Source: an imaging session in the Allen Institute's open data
# Cells that signal a familiar picture after it has gone

When a picture leaves the screen, most of the neurons it excited in this patch of mouse visual cortex fall quiet within about a tenth of a second. Then another set takes over. About one excitatory cell in eight is most active in the blank between pictures, and these cells are particular about which picture has just vanished. Their activity lasts longer as the picture repeats, and in some it continues for more than a second if the next one fails to arrive. Most of it disappears when the mouse stops running.

The cells that respond to the pictures themselves hold a second surprise. Repetition halves the visual signal in the tissue around them, yet they appear to lose only about a tenth of their response to their favourite picture. In this circuit, repetition seems to trim the weak responses more than the strong ones and to prolong the trace left behind.

## The circuit and the experiment

The recording follows 190 excitatory neurons in the primary visual cortex of one five-month-old female mouse. They lie 375 micrometres deep, which puts them roughly where layer 4, the main recipient of thalamic input, meets layer 5, a main output layer. The cells make the calcium indicator GCaMP6f, which brightens when they fire. "Activity" below means that signal with its slow decay discounted. The mesh of dendrites and axons between cell bodies, the neuropil, gives a pooled signal from many other neurons.

The mouse had been trained to lick when one of eight natural images changed to another, and had seen them in 14 earlier sessions. On this day the spout was withdrawn and there was no reward. Each image appeared for 250 ms, followed by a 500 ms grey gap, and was typically shown 11 times, and up to 30, before changing. The hour held 4,615 flashes, 356 changes and 192 omitted flashes. Five minutes of grey screen came before and after, and a short film, shown ten times, ended the session.

The mouse ran for 95% of the hour and covered about 580 metres. Nearly everything below therefore describes the cortex of a running animal.

## Two populations take turns

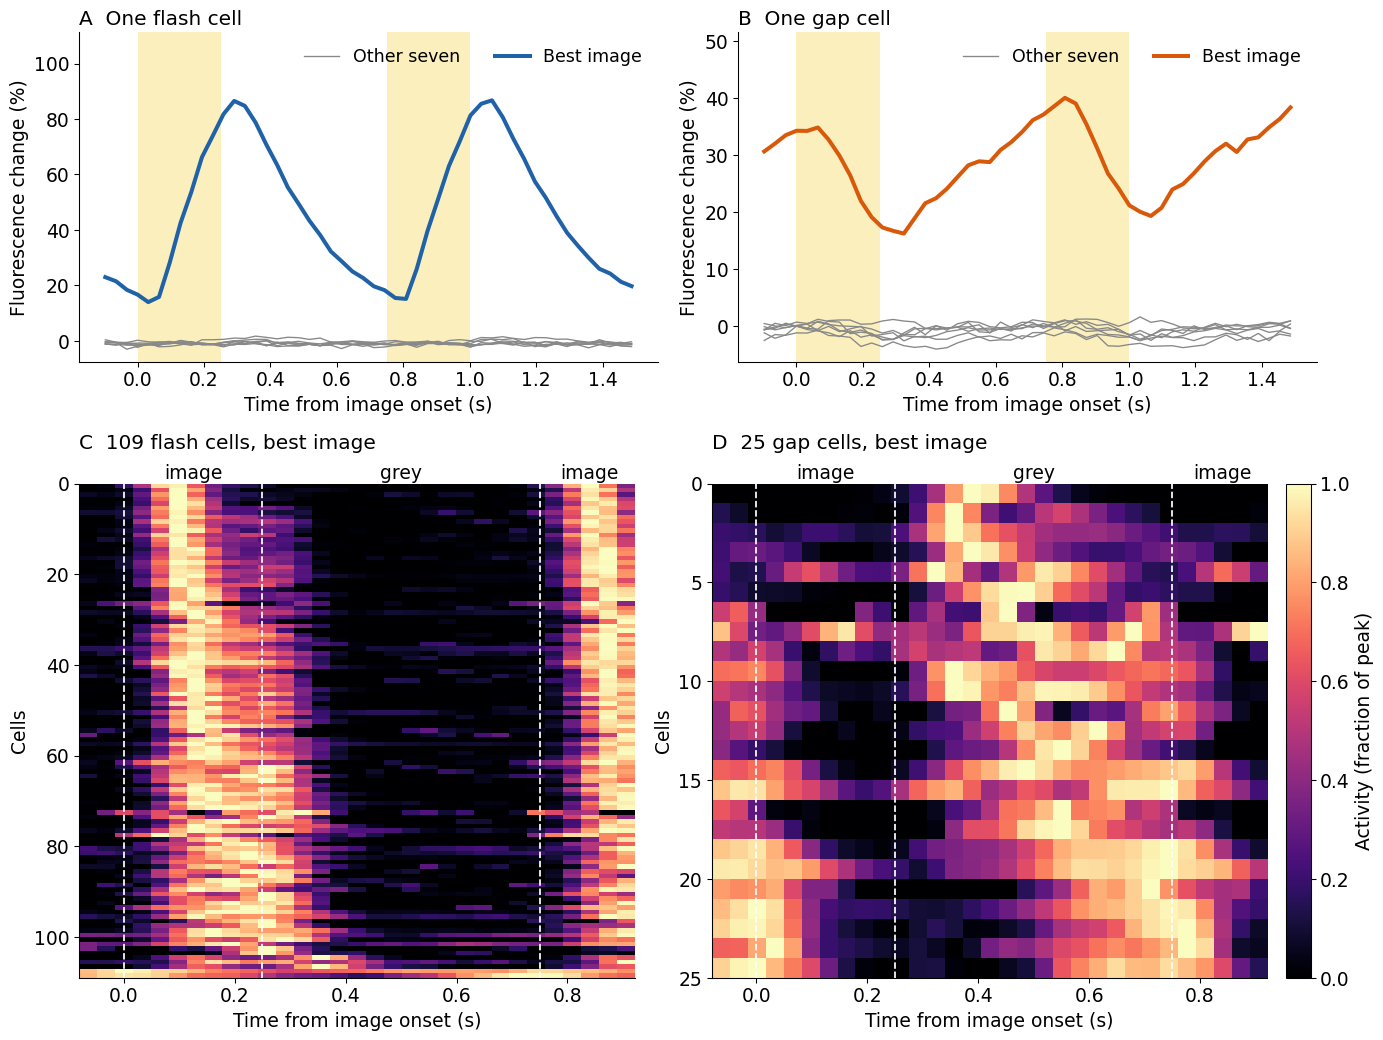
The upper panels show two clear examples, with yellow marking the image. The lower panels show every cell of each kind, ordered by timing on half of the trials and displayed on the other half.

**1. Each image drives a small, fast group.** Of the 190 cells, 109 (57%) responded mainly during an image. Call them flash cells. In 74 of them, no second image reached half the response to the best one. Each image recruited 14 to 31 cells. About 25 cells answered their best image on more than nine showings in ten, but the typical cell did so detectably on little more than half. Together the flash cells identified the image on 99% of held-out flashes.

The stronger flash cells reached half their peak activity a median of 80 ms after image onset, most between 60 and 105 ms. Their order was almost identical in separate halves of the trials (rank correlation 0.94). Such sparse responses are the standard result for familiar images (Garrett and colleagues, 2020). They probably arise because only a close match between picture and receptive field lifts a cell above the inhibition that every picture recruits.

**2. Gap cells report the image that has just disappeared.** Twenty-five cells (13%) were most active during the grey gap. On average they fell nearly silent while the image was on and resumed afterwards. Fourteen reached half their peak within 100 ms of the image ending, as an ordinary offset response would. The other eleven took 150 to 360 ms. This order was also repeatable (rank correlation 0.84), so between them the cells covered the whole gap.

The screen is the same grey in every gap, yet all 25 cells distinguished among the preceding images, and ten were essentially tuned to one. Late in the gap, their fluorescence identified the preceding image 65% of the time, against a chance level of 12.5%. With leftover calcium discounted the figure was 48%. Running, pupil size, eye position and brain movement together managed only 15 to 17%. The surrounding neuropil also retained image information, but its signal was falling while the gap cells' signal rose, so it cannot simply be their source.

Gap cells were also busy on a steady grey screen, at least four times as active as flash cells, although only about five were active much of the time. About a third burst after rapid eye movements in one direction, briefly tripling the group's activity. Slowing or brain movement alone did not do this. Visual cortex is known to receive a direction-specific eye-movement signal from the thalamus (Miura and Scanziani, 2022), though here the screen's edge shifting on the retina could also be responsible. The preceding image was just as readable in gaps without eye movements.

Images biased this background in both directions. After its best image nearly every gap cell exceeded its own grey-screen level, and after its worst image 24 of 25 fell below it. The source of the bias is unknown. A simple rebound would predict that the images which suppress a cell most are followed by the most activity. Across cells there was no consistent relation of that kind (median correlation 0.02), although suppression is hard to see in calcium. Other work has found a late, orientation-selective depolarization in mouse visual cortex that lasts about two seconds after a flashed grating (Funayama and colleagues, 2015). That wave was not evident after flashes longer than 200 ms, however, so it may not apply to these images.

## What repetition does

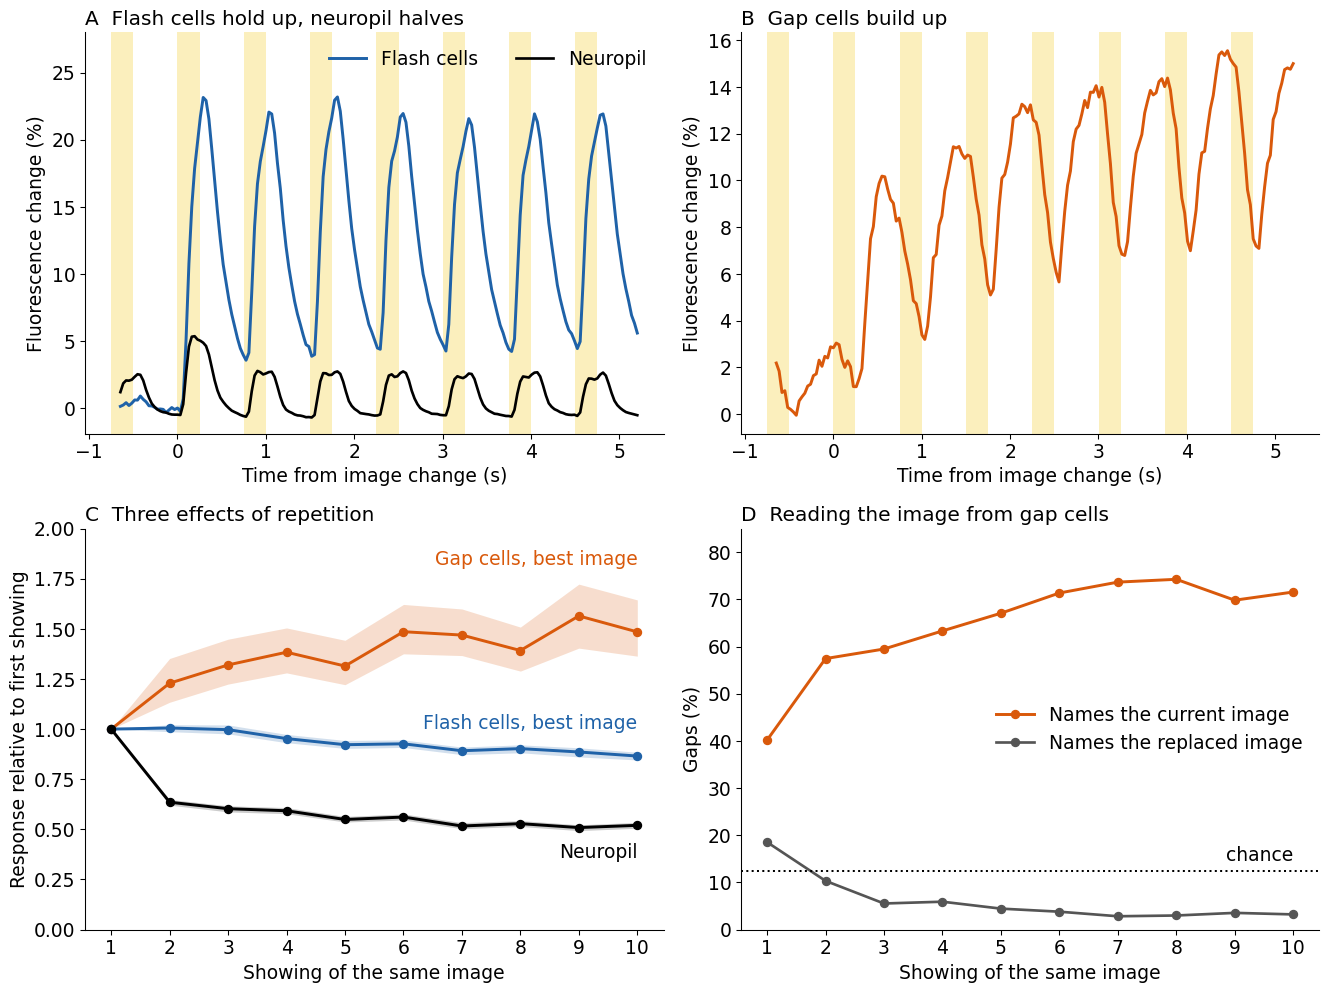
The upper panels follow cells as their best image replaces another and repeats, with the neuropil averaged over all changes. The lower panels follow the first ten showings.

**3. The trace in the gap builds up over seconds.** By the fifth to tenth showing of their best image, gap cells were 45% more active than after the first (95% interval across cells and trials, roughly 10 to 95%). Eighteen of the 25 increased. Activity after other images did not grow. Most of the gain was in duration: the early part of the gap rose by 14%, while the late part nearly doubled. A first showing left a brief response, and later showings left one that lasted until the next image.

The preceding image could be read from these cells' fluorescence in 40% of first gaps and 71% of gaps after the fifth to tenth showings. Part of that improvement reflects a changing pattern, since a readout fitted only to first gaps rose from 43% to just 48%. A new image overwrote the trace quickly. About 17% of the old image's effect survived into the first gap after a change, and none into the third.

The build-up was the same size when pauses in running were excluded, and it remained 35% if the indicator was assumed to decay more than twice as slowly. A more conservative measure that counts only abrupt calcium events showed an insignificant 8% rise overall, because early events shrank while late ones more than doubled. The lengthening of the response is therefore firmer than the growth in its total.

My best guess is that this is a kind of afterimage. Each flash would adapt the pathways carrying that picture a little further, until plain grey acts on them like a faint negative of it. That would explain the selectivity, the accumulation and the quick overwriting without any learning. Reverberation within cortex, strengthened by training, could produce much the same pattern.

**4. Flash cells' strongest responses adapt least.** The neuropil response fell to 64% on the second showing and to 53% by the fifth to tenth. It fell for all eight images. Flash cells seeing their best image lost nothing on the second showing and still gave 90% by the fifth to tenth (95% interval, 87 to 94%), although some cells halved and others grew. Their response to the second-best image fell to 81%. Their pooled response to all seven other images, a faint signal that is hard to separate from the neuropil, fell to 54%. Repetition therefore sharpened their tuning.

How much they lose depends on the measure. A lighter neuropil correction gave 83% for the best image. Counting abrupt events gave 47%, but that measure both inherits neuropil signal and removes slowly accumulated fluorescence. It too showed sharpening, with the other images falling to 28%. The fluorescence peaks themselves stay nearly level.

Repeats were also answered sooner. In 22 of the 23 strongest flash cells the response to a newly changed image rose later than the response to a repeat, by about 15 ms on average. Leftover calcium is an unlikely cause, because the delay was almost absent after an omission, when the previous signal had faded.

One explanation could cover both effects. A changed image would arrive through rested synapses and set off a broad volley, along with inhibition that briefly holds back even the best-matched cells. With repetition, excitation and inhibition would weaken together, removing marginal responses and leaving strong ones intact. Inhibition was not measured here. Earlier work on this task found that a model with depressing synapses matched mice better than one with persistent activity (Hu and colleagues, 2021). This session shows both adaptation and lingering activity, though the second may be a product of the first.

## When the picture fails to come

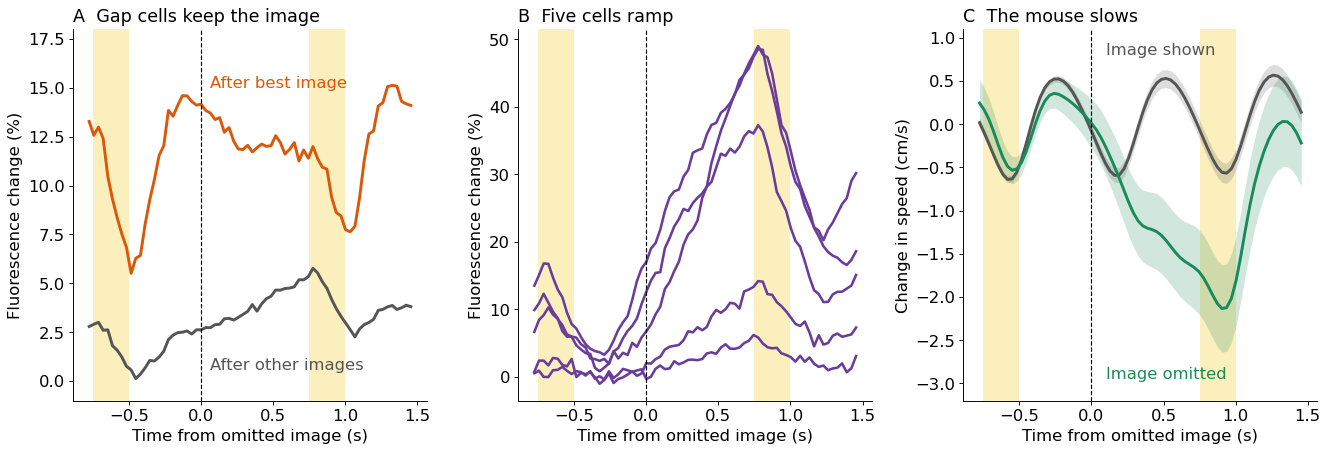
The dashed line marks the moment an image was due. Yellow bands mark the images before and after it.

**5. An omission lets some gap activity run on.** Flash cells did not fill in their missing picture: their activity was about 4% of a normal response. About two in five gap cells carried on at half their usual level or more, while as many fell quiet. Between 0.9 and 1.25 seconds after the last image ended, the group was still nearly twice as active after each cell's best image as after the others. At the end of the omission the cells identified that image 25 to 41% of the time, depending on how strictly leftover calcium was discounted. The trace was fading but still present.

Five cells, three of them gap cells, did something more striking. Their activity climbed throughout the lengthened blank until the next image cut it off. Together they reached two to four times their level on a steady grey screen, depending on the measure, so they were doing more than returning to rest. The three largest ramps began well before the image was due, and none showed an obvious jump at that moment.

Ramps like these are known in VIP interneurons, a class of inhibitory cell, and were reported to be rare in excitatory cells (Garrett and colleagues, 2020). Electrical recordings in the same task also show cortical firing that ramps through an omission without interruption (Nitzan and Buzsáki, 2025). A slow release from image-driven inhibition, with an overshoot, would suffice. No detector of violated expectations is required.

The mouse's running followed the flashes, waxing and waning by about 1 cm/s with each cycle. During omissions it slowed by 1.7 cm/s. The ramps were just as large on omissions without slowing. Image changes, the events it had been trained to report, produced no measurable change in speed or pupil size.

## State, shared variability and the passing hour

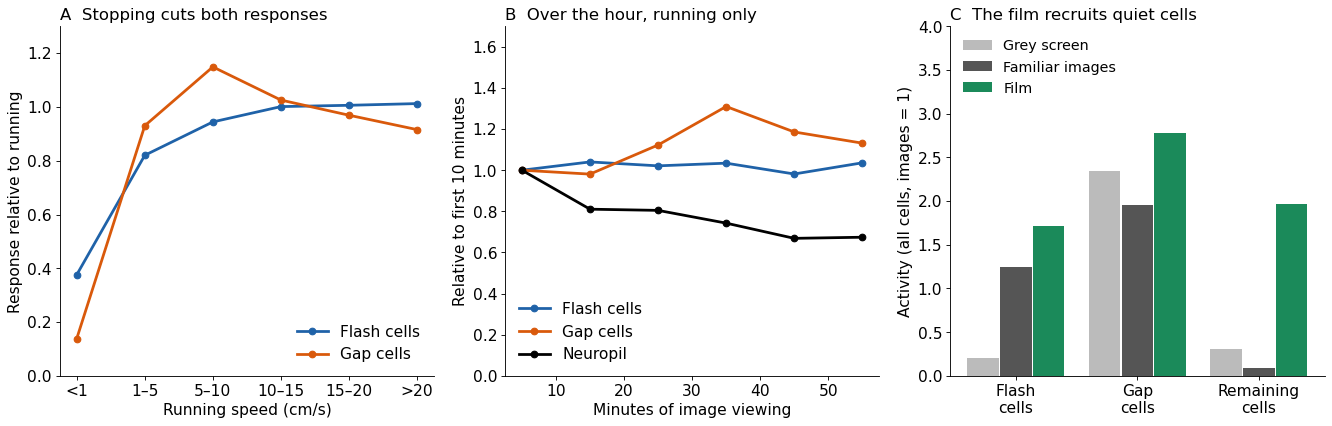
The panels show how responses depended on running speed, how they changed over the hour, and how active each group was under three kinds of stimulation.

**6. Running acts almost as a switch.** The mouse stood still for 154 flashes, spread over 55 pauses. Flash cells then gave only 38% of the response they gave during nearby running, and 108 of the 109 were weaker. Gap cells fell further, to a fifth or less. Flash cells still identified the image 79% of the time during pauses, whereas gap cells dropped to 23%, from 62% during nearby running. Much of that contrast reflects the flash cells' greater numbers and stronger signals: small groups of them that scored about 60% during running fell to 32%.

Once the mouse was moving, speed hardly mattered. Average flash responses differed by about 1% between 10–15 cm/s and speeds above 20 cm/s. During running, a large pupil added only 8% compared with a small one. Blinks did not explain the loss during pauses. The brain did shift slightly when the mouse stopped, but responses were still halved in the steadiest pauses.

Locomotion is known to raise visual responses, although the popular account in which it simply lifts inhibition has been challenged (Pakan and colleagues, 2016). The step seen here suggests a modulatory input that saturates at a walk. The pupil also shrank during pauses, so movement and arousal cannot be fully separated.

**7. Cells with the same preference share brief fluctuations.** During running, flash cells that preferred the same image varied together modestly from one showing to the next (mean correlation 0.08, 704 pairs). Their correlation did not fall with distance across the field. Gap cells that preferred the same image also varied together (0.14, though from only 33 pairs). Between a flash cell and a gap cell with the same preference, the correlation was 0.008.

A strong flash response thus did not predict a strong gap response. Nor did a strong gap response predict a larger or smaller answer to the next flash (0.007). This need not mean that the groups have separate inputs, because they are active at different moments. Even between gap cells, the correlation fell to 0.02 when one was measured early in the gap and the other late. Flash cells compared across successive showings gave the same low value. Whatever input the cells share probably varies within a few tenths of a second.

Some variability came from the eye. Among 64 strongly driven cells, eye position predicted a median 6.5% of response variance, compared with 3% for speed and under 1% for pupil size. The same shift of gaze helped some cells and hindered others, as expected when a picture slides across small receptive fields.

**8. The selective responses last the hour while the background fades.** Between the first and last quarter hours, counting only running periods, the neuropil response fell by 30%. The mouse slowed from 21 to 11 cm/s over that time, but the fall was still 26% at matched speeds. Resting fluorescence in the cells dimmed by only about 3%. The summed response of flash cells to their best images did not change. That of gap cells rose by 15%, but not reliably, since only about half of them increased. For flash cells and neuropil, the hour thus resembled a slow version of a single run of repeats, perhaps through habituation of weakly tuned inputs.

Individual cells were less steady than their sum. Although 92 of the 109 flash cells kept their best image, 33 weakened and 17 strengthened. These trends kept most of their size once gaze, speed and pupil were taken into account. They could reflect changes in the cells or a slow shift of the imaging plane.

The 56 cells that belonged to neither group were far from inert. The closing film drove 31 of them reliably, to a median peak fluorescence change of 27%, compared with 1 to 2% for their best still image. The whole population was about twice as active during the film as during the flashes. The film offers motion and many more scenes, so this need not mean that familiarity had silenced those cells. Eight pictures sample very little of what they can respond to.

## What this session leaves open

These results come from one plane in one mouse on one day. The division into flash and gap cells is a description of behaviour, and it is not absolute: ten gap cells also responded during some image. Their number ranged from 17 to 37 under different criteria, and a few overlapping cell outlines may share a signal.

The session shows that, in a running mouse with nothing to earn, a small set of excitatory neurons carries information about a picture across the interval that its trained task requires it to bridge. It does not show that the mouse uses this trace, or that training created it. Unfamiliar pictures, longer blanks and recordings from the thalamus would help tell a learned memory from an afterimage.

